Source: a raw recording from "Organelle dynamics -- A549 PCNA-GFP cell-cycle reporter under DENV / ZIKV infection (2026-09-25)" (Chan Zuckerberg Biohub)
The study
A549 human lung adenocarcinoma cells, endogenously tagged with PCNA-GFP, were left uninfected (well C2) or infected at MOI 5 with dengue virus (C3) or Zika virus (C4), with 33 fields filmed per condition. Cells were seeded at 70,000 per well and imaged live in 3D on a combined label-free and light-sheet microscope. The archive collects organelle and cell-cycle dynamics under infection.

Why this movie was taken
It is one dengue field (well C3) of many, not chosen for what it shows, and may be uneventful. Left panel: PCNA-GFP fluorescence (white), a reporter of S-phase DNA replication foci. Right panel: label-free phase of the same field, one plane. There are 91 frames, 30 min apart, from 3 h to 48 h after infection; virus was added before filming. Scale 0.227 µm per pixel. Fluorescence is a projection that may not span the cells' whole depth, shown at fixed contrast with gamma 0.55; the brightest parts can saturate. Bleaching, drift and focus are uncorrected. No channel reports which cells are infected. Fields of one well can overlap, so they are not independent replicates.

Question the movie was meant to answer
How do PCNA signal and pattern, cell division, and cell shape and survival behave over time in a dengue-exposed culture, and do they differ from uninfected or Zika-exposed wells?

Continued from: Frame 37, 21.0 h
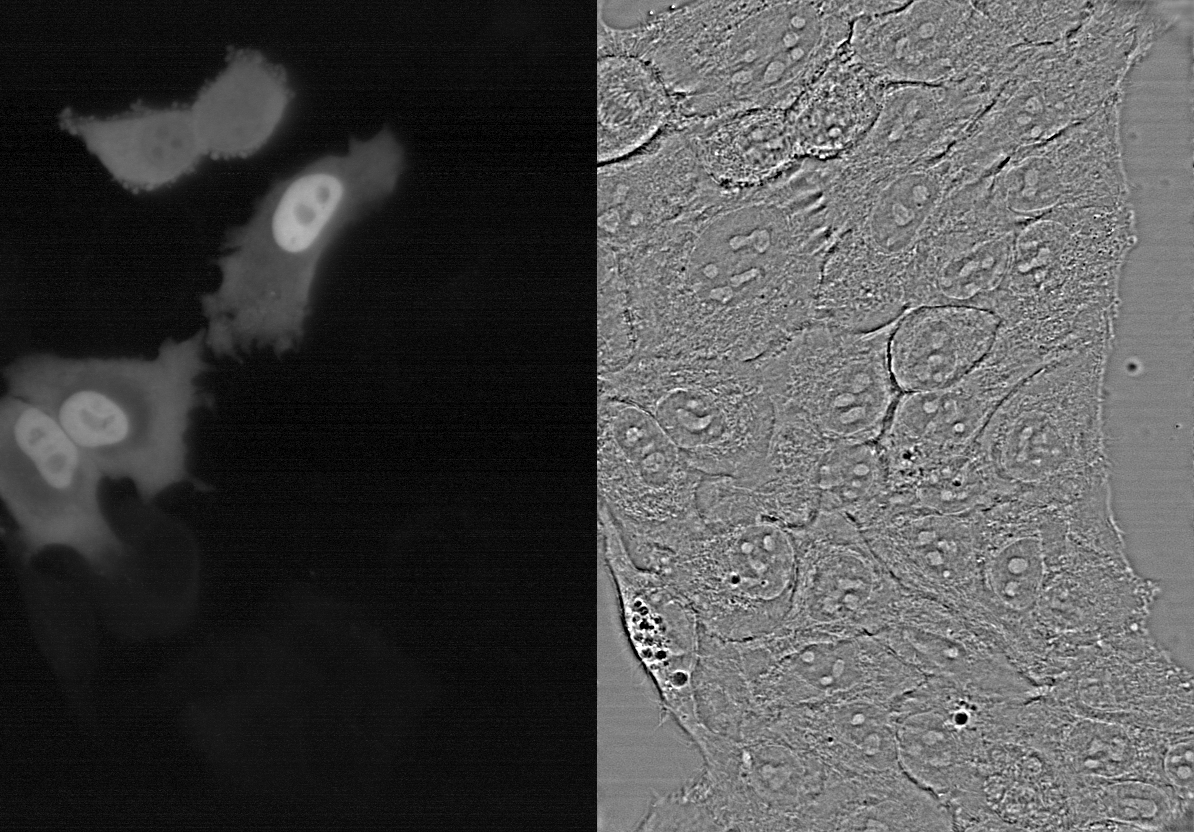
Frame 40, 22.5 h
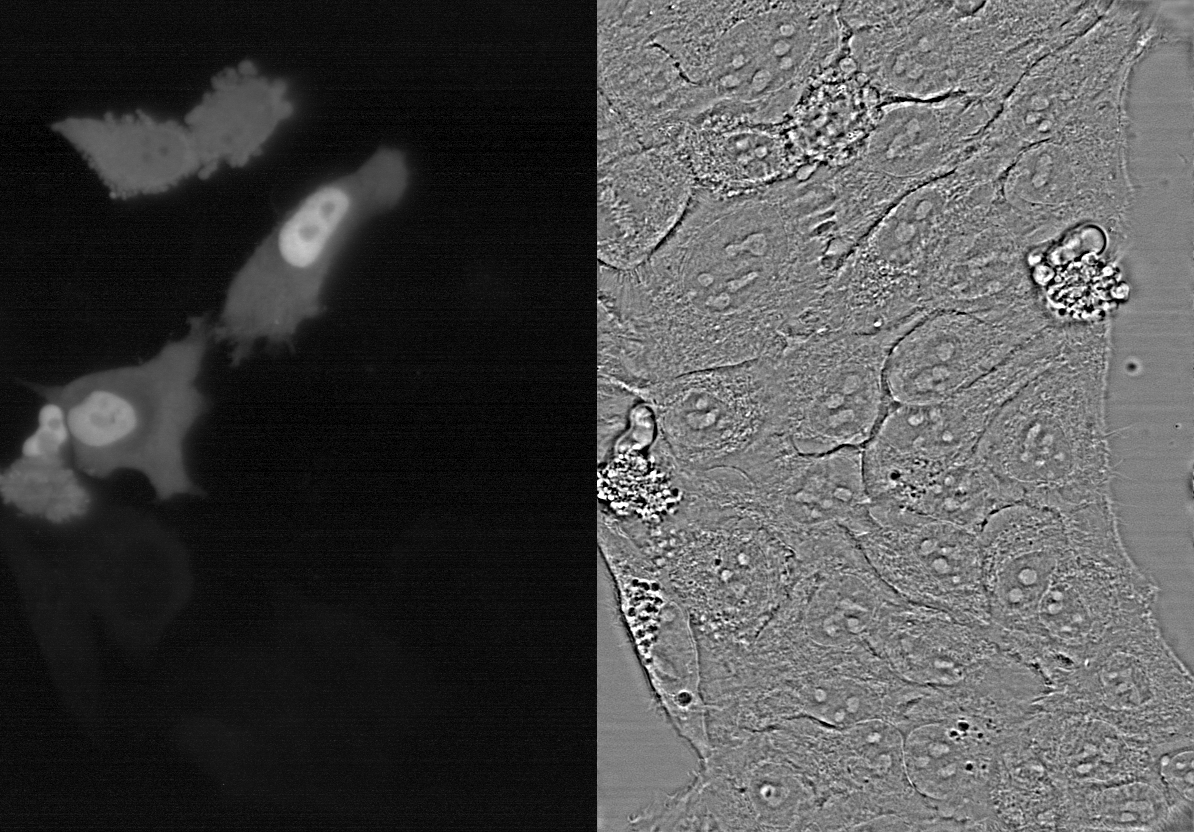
Cell death now appears, probably by apoptosis. Between 21.5 and 22.0 h, one of the two G1 daughters of the lowest reporter cell collapses into a granular, blebbing body about 7.5 h after division. Much of its PCNA lies in bright lobes bulging from that body by 22.5 h, perhaps a fragmenting nucleus or blisters holding released nuclear protein. Its sister stays spread with smooth nuclear PCNA, so shared ancestry did not synchronise their fates.

An unlabelled cell at the free margin collapses in the same half hour, leaving retraction fibres, then becomes more compact and blistered. Neither has respread, unlike the earlier blebbing cells.

One daughter of the upper cell also becomes heavily blebbed by 22.5 h and may be next. Neither daughter of that pair has concentrated PCNA in its nucleus 3 h after cleavage, which makes defective import or a leaky envelope more plausible. The middle cell stays diffuse. Death at 22 h would be early for dengue in this line: in another study, A549 cells all infected with DENV-2 looked like mock cells at 28 h [PMC3966871]. Dengue-induced apoptosis, light stress and background death all remain possible.

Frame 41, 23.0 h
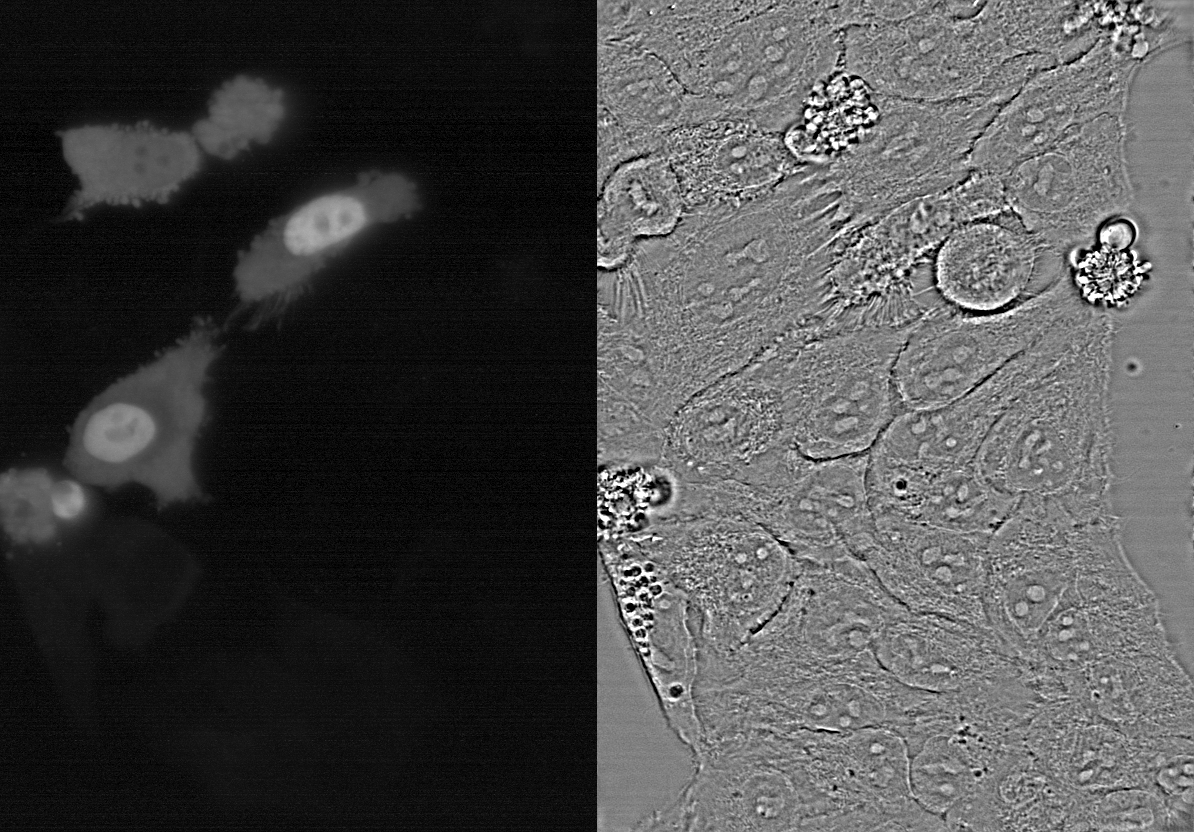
Death spreads in the sheet. The more heavily blebbed daughter of the upper cell has now collapsed into a compact, blistered body, about 3.5 h after cleavage, which fits the apoptosis suspected at 22.5 h. Its sister stays spread with visible nucleoli, but blebs along its margins and still shows no nuclear enrichment of PCNA. The earlier dying G1 daughter has not recovered: its PCNA-rich lobes have given way to one round blister with a bright cap. The unlabelled cell at the free margin also stays compact. Another blistered body lies at the upper end of that margin, but it is only partly in view and could be a corpse or a blebbing division.

The middle cell is losing adhesion, pulling in its lower edge and leaving retraction fibres. PCNA remains confined to its nucleus, slightly mottled at one end, so the envelope is intact; early death, stress or preparation for mitosis all remain possible.

Division continues alongside death. Next to the surviving upper daughter, an unlabelled cell that was still spread at 22.5 h has rounded and holds a thick bar of condensed chromatin, so it is in mitosis. Beside the middle cell, another has rounded smoothly without blebs and is probably entering mitosis.

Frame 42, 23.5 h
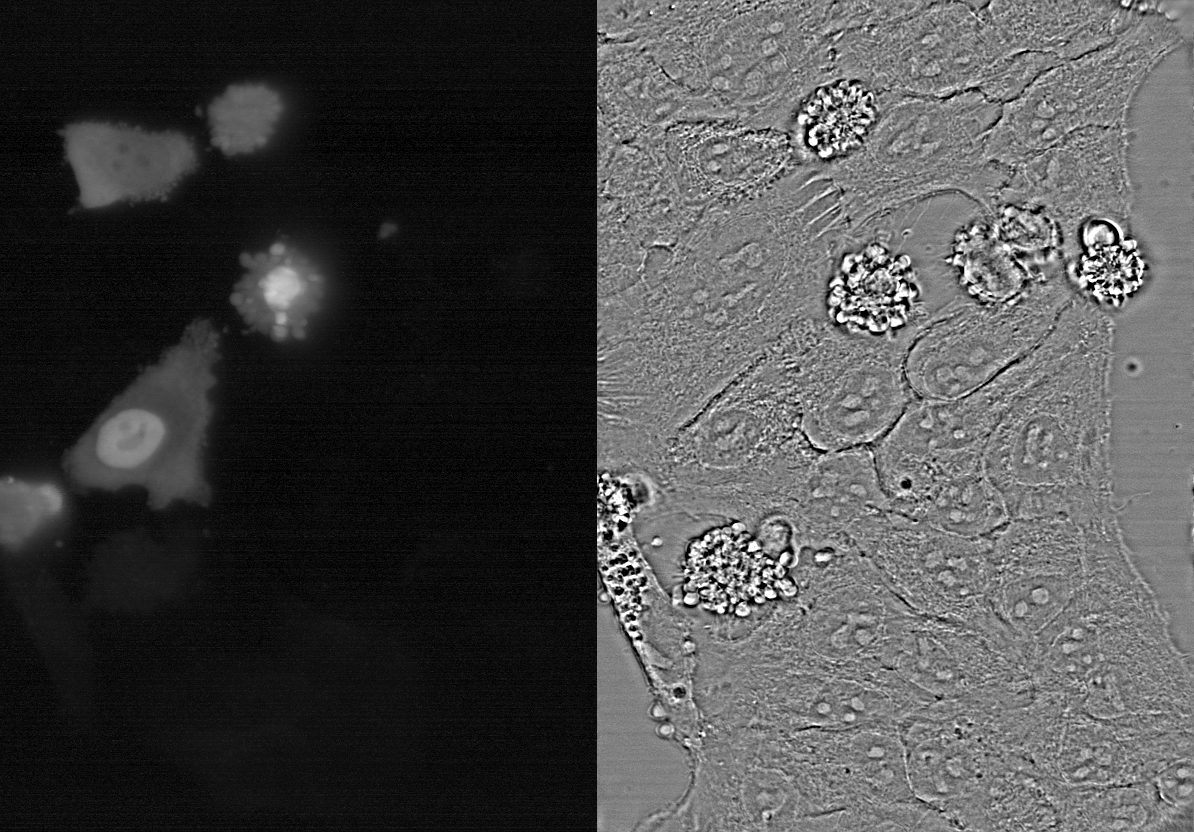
The middle reporter cell dies, probably by apoptosis, which settles last frame's ambiguity. Within 30 min it detaches and collapses into a blistered body, leaving a PCNA-containing scrap where its upper end had been. Its PCNA stays concentrated in a shrunken central mass, with some in blebs. In both reporter mitoses PCNA instead spread almost evenly through the cell, so this looks like nuclear condensation. The cell spent the 20 h to 23 h without S-phase foci and never divided.

The smooth round cell beside it has become two touching, blebby bodies. That fits cleavage after mitosis, though respreading must confirm that they survive. Beside the vesicle-laden edge cell, a spread cell with little PCNA has also collapsed into blisters, so death is not limited to strong reporter cells.

The surviving G1 sister keeps smooth nuclear PCNA, while the upper daughter still lacks nuclear enrichment 4 h after cleavage. Clustered deaths could reflect dengue, but infection and light stress cannot be separated here.

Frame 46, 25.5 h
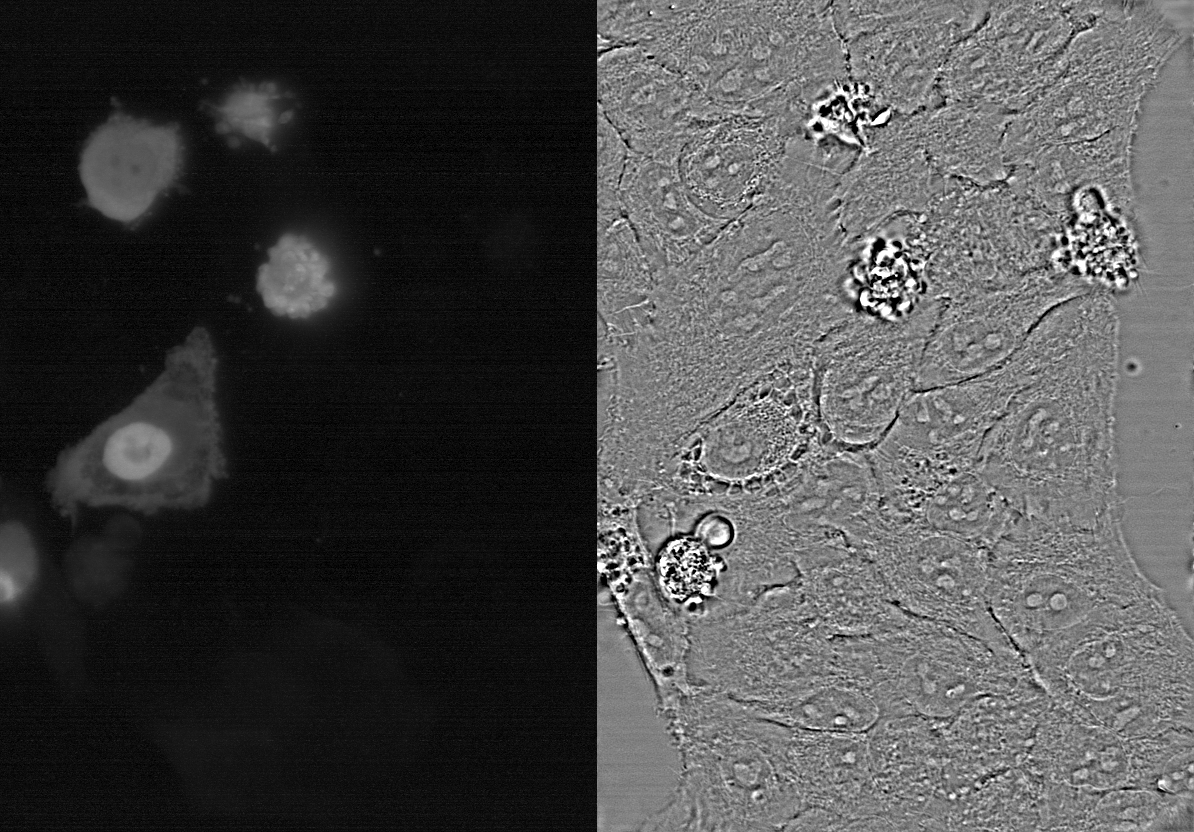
The middle cell's death advances: its PCNA leaves the condensed nuclear mass by 24.0 h and spreads almost evenly through the blebbed body, so its nuclear barrier has probably failed. It then shrinks without respreading. The spread cell that collapsed beside the vesicle-laden edge cell also compacts, and the upper dead daughter becomes ragged.

The surviving G1 sister is now stressed. By 25.5 h vacuoles ring its nucleus and PCNA is excluded from dark pockets in its cytoplasm, yet nuclear PCNA stays smooth and enriched 11 h after division, so its envelope is intact. Swollen ER or endosomes are possible; Zika causes ER-derived vacuolation in other cells, but nothing here ties this to dengue. The upper daughter rounds up, still without nuclear enrichment after 6 h.

Division continues: the two blebby bodies of 23.5 h flatten by 24.0 h, confirming cleavage, and a lower cell forms two daughters by 25.0 h that appear respread by 25.5 h. Other unlabelled cells contract and relax, so contraction alone does not predict death.

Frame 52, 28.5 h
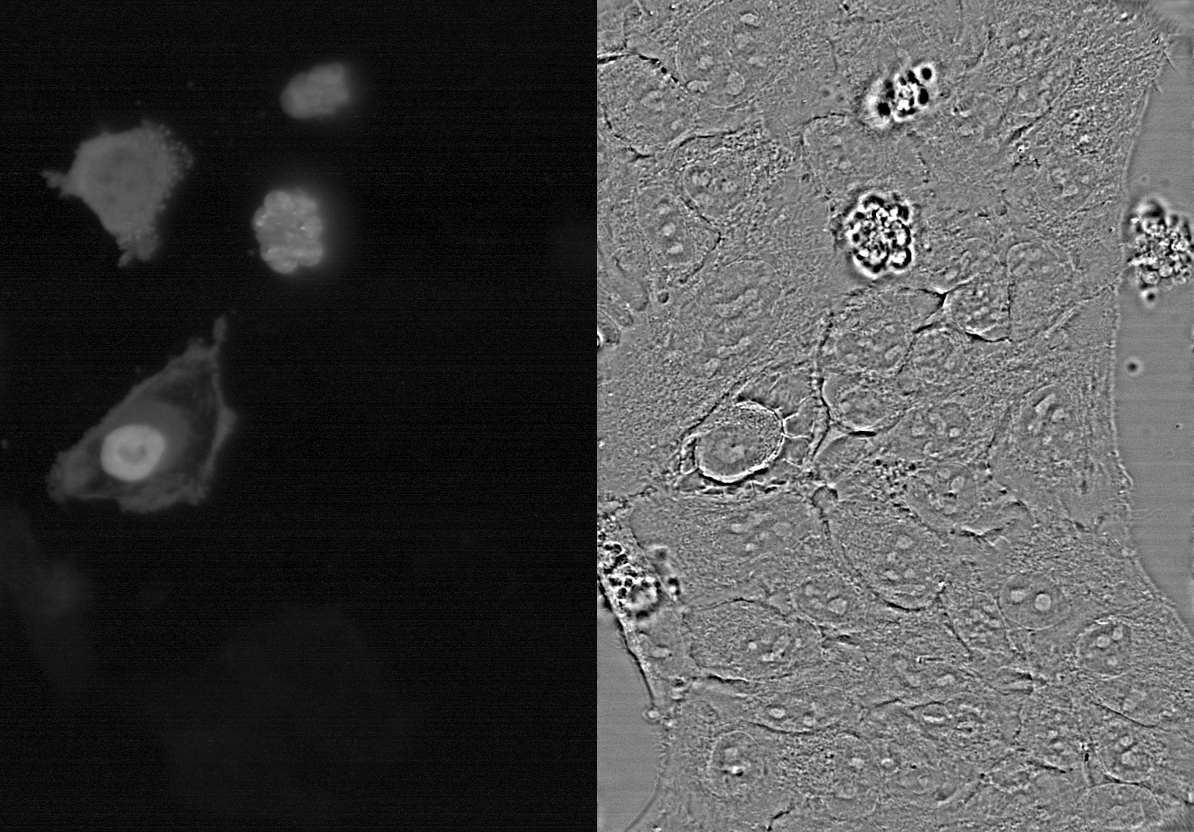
The stressed G1 sister's vacuoles enlarge and probably fuse. By 28.0 h fewer, larger compartments surround its nucleus, and by 28.5 h a sharp outline encloses the nuclear region, joined to the periphery by thin strands. PCNA stays out of these spaces but smooth and enriched in the nucleus 14 h after division, so the envelope still holds and no S-phase foci have formed. Swollen ER or endosomes remain possible. The cell also retracts along one side, leaving a thin process.

The upper daughter respreads from about 26.5 h, so its rounding was not the start of death. Nine hours after cleavage its PCNA is still not enriched in the nucleus, which makes merely slow import unlikely.

Division continues nearby: an unlabelled neighbour rounds at 26.0 h and forms two daughters by 26.5 h; another rounds at 27.5 h and has probably cleaved by 28.0 h. No new death is clear. Older corpses shrink or shift, and the free-margin one leaves the sheet.

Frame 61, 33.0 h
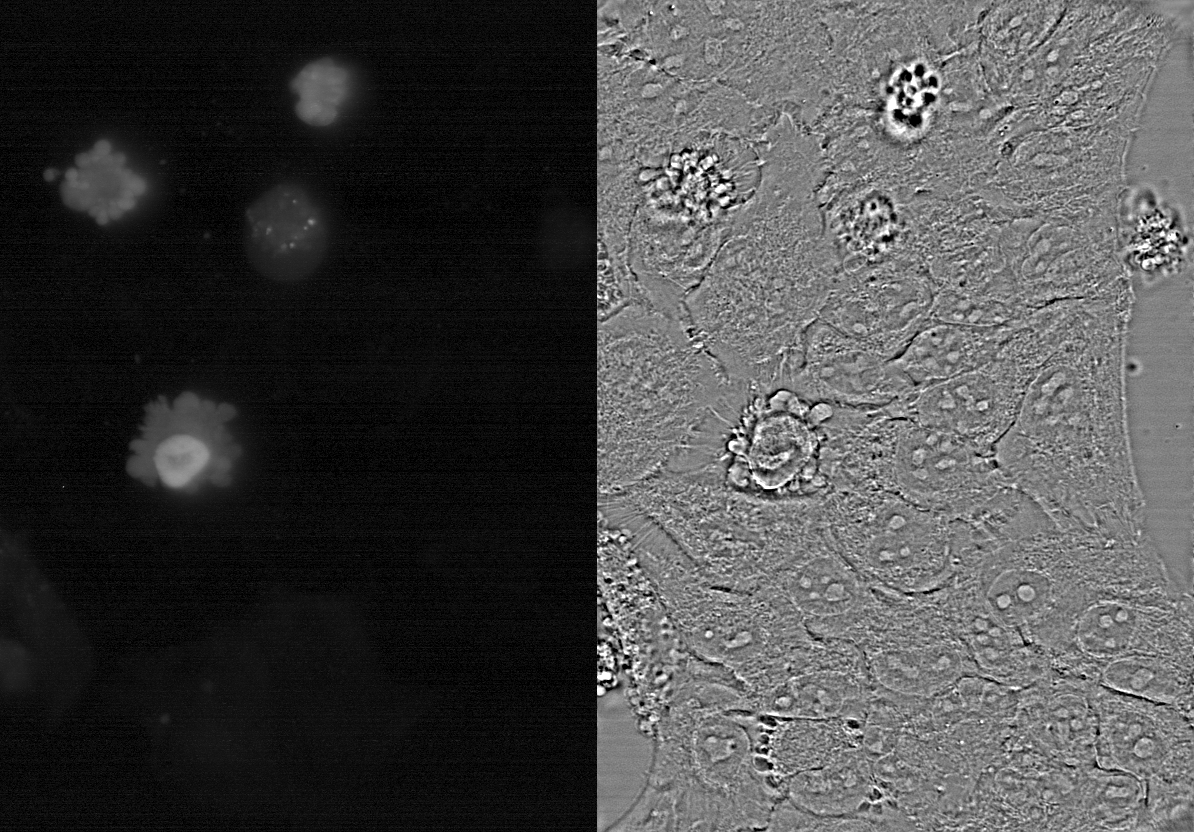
The last two strongly expressing reporter cells collapse between 32.5 and 33 h, probably by apoptosis. In the surviving G1 sister, the PCNA-free spaces narrow and the sharp outline around the nucleus fades by 31.5 h, so its vacuolation was partly receding, yet by 33 h it is a rounded, blebbing body. Its PCNA stays concentrated in a smaller nucleus, which argues against mitotic rounding. It lived about 18 h after division without showing S-phase foci. The upper daughter blebs all over about 13 h after cleavage, never having enriched nuclear PCNA.

An older reporter corpse inflates smooth blisters by 29 h, then loses about four fifths of its PCNA signal by 30.5 h, leaving bright specks. Its membrane has probably failed and let soluble PCNA escape, as in secondary necrosis.

Division goes on next to these dying cells: an unlabelled neighbour of the G1 sister splits into two daughters with condensed chromatin at 32.0 h and is flat by 32.5 h. Low in the sheet, a row of small clear compartments opens around another unlabelled cell by 33 h, perhaps milder vacuolation.

All strong reporter lineages have now died, while most weakly labelled or unlabelled neighbours remain spread. Infection could contribute, but this bias raises the possibility of reporter-related or light stress.

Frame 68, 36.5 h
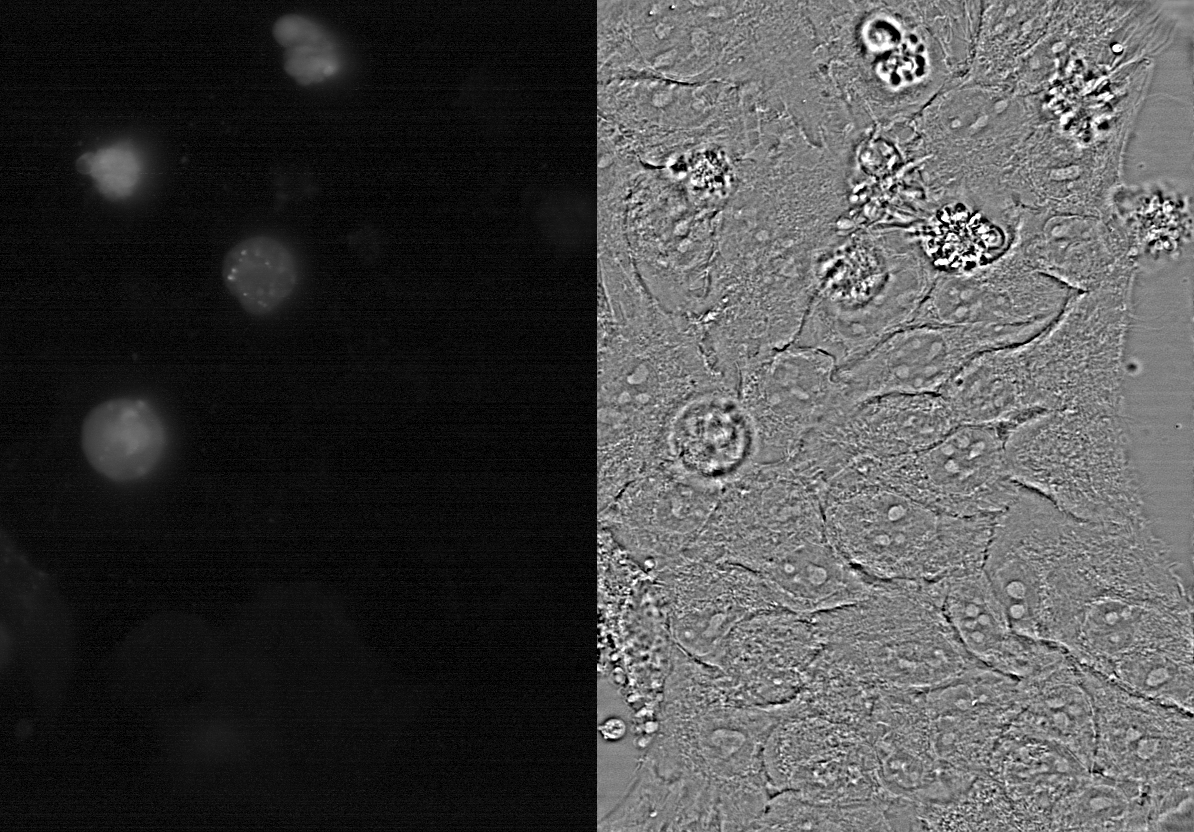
Death now spreads to cells with little PCNA, while the last strong reporter cell passes from apoptotic blebbing toward secondary necrosis. In that G1 sister, PCNA leaves the shrunken nucleus for bright lobes and ring-like blisters by 34.0 h, so the nuclear barrier has probably failed. Its blebs are largely gone by 35.5 h, leaving a smooth, round body with nearly even PCNA and a few bright spots. Water entry may be swelling it, but it has not dimmed like the older corpse, so its plasma membrane probably still holds protein. The upper daughter compacts without recovering.

Three weakly labelled or unlabelled cells collapse into blistered bodies and do not respread: one near the free margin by 33.5 h, then two close together by 35.0 and 36.0 h. This weakens the reporter-related explanation and fits progressing infection better, though cumulative light stress remains possible.

Division persists: one pair of daughters at 35.0 h flattens by 35.5 h, and a weakly labelled cell rounds at 35.5 h, cleaves by 36.0 h and has respread by 36.5 h.

